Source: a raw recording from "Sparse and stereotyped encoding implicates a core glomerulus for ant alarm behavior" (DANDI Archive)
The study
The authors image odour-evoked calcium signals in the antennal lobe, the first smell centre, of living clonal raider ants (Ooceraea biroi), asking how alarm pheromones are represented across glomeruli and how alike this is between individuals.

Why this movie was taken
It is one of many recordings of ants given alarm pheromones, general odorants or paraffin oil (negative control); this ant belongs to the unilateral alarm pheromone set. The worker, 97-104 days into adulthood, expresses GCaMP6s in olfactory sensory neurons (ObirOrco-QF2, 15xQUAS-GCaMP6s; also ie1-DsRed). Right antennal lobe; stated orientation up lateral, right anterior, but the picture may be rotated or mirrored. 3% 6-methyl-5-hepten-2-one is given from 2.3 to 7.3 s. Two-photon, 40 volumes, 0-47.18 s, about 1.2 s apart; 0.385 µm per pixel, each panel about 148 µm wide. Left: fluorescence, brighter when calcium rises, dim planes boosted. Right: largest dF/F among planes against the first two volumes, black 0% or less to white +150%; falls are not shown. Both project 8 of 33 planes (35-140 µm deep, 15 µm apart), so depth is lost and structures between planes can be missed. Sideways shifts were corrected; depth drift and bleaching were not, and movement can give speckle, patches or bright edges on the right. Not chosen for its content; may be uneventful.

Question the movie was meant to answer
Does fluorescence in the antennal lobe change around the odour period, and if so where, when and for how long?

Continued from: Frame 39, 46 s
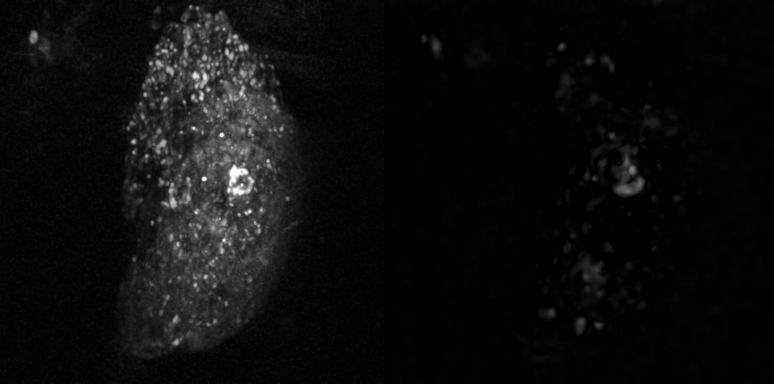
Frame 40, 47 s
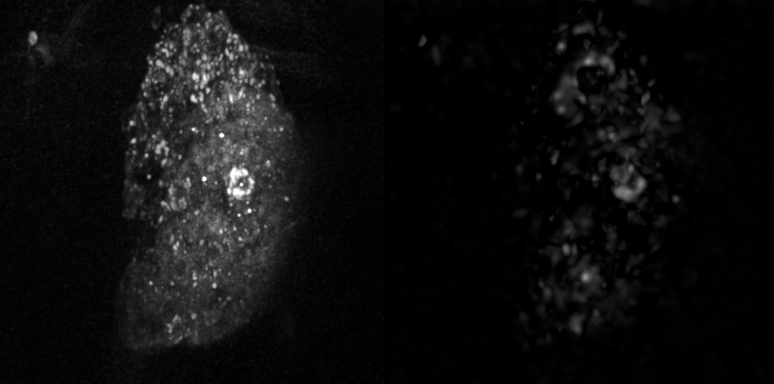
The ring-shaped glomerulus ends the recording with its sensory-terminal calcium signal still raised, about 40 s after odour offset, while the brain has probably slipped away from its baseline depth once more. The narrow-end patches return in one volume, wrapped around a dark area at or below baseline, and speckle spreads through the lobe as the glomerulus's terminals again encircle its core more evenly. The glomerulus strengthens by about a quarter with this shift, far less than the narrow-end patches, which more than triple.

The neighbouring patch is again present, now smoother and about half as strong as at 40 s, after surviving at both apparent depths. About a third to two-fifths of it overlaps the ring's narrow-end half and the rest lies outside. It could be an adjacent glomerulus, the ring's incoming axons or part of the same glomerulus at another depth; the flattened view cannot separate these.

A sustained rise in one glomerulus remains the best-supported change. Because it recurs in this ant's second recording with the same odour and not with 4-methyl-3-hexanol, it is probably odour-evoked. Prolonged firing or lingering odour could sustain it, with some residual depth drift adding to the signal.

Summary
Receptor-neuron axons bring odour signals from the antenna into the antennal lobe. In insects generally, axons sharing a receptor converge on one glomerulus. Spikes admit calcium to their terminals, which GCaMP6s reports.

From 0 to 5 s, covering rest and over two seconds of odour, no glomerulus responded convincingly. One mid-lobe glomerulus, already containing bright terminals, formed a faint dF/F arc at 6-8 s, a thin ring at 10 s and a clear rise by 11 s. It neared a plateau by about 15-17 s, roughly 60% brighter than before relative to its surroundings, and stayed raised until 47 s.

The brain probably changed depth repeatedly. Around 12, 16, 19, 27, 33 and 46 s, narrow-end patches and much of the speckle faded, then returned. The glomerulus often switched between crescent and fuller disc but remained positive, so its rise is mostly real and partly exaggerated by displacement. A patch beside it appeared suddenly at 38 s and faded over several seconds. Most other patches followed the shifts.

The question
Yes: fluorescence changes in one mid-lobe glomerulus. It begins to brighten at about 6-8 s, late in or just after the odour, is clear by 11 s and stays raised to the end, roughly 36 s or longer. The 27 s volume is the best single piece of evidence, because its signal survives when surrounding displacement is smallest.

The response is slow but probably odour-evoked. A second recording of this ant with the same odour shows the same glomerulus rising over the same seconds and staying bright, and a similar mid-lobe ring brightens from about 8-10 s in two other ants given it. In this ant, 4-methyl-3-hexanol does not brighten the glomerulus but drives two others from about 6 s, so part of the delay is probably late odour arrival. No paraffin oil trial was available for comparison, and brief or weak responses, or ones between planes, could be missed.

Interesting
1. One glomerulus stays raised for over half a minute after a five-second pulse. Prolonged receptor-neuron firing or lingering odour could cause this. I am fairly confident that the rise is real and odour-evoked, but not of what sustains it. In this ant, the glomeruli answering 4-methyl-3-hexanol fell back substantially within about 40 s, so persistence may differ between receptors or odours. Measuring odour at the antenna while recording receptor-neuron spikes would separate these, with paraffin oil trials as the control.

2. The glomerulus's labelled terminals surround a darker core. Receptor axons may occupy the shell while projection neurons or interneurons fill the core. The ring is clear, but what fills the core is a guess. Co-labelling these cells with a synaptic marker in fixed brains would test it.

3. The brain seems to alternate between recurring positions, often within one volume. Muscle contraction or haemolymph pumping could do this. I am fairly confident of a recurring shift, but not of its cause. Faster imaging of a calcium-insensitive label, alongside recordings of muscle and heart activity, would show whether they coincide.

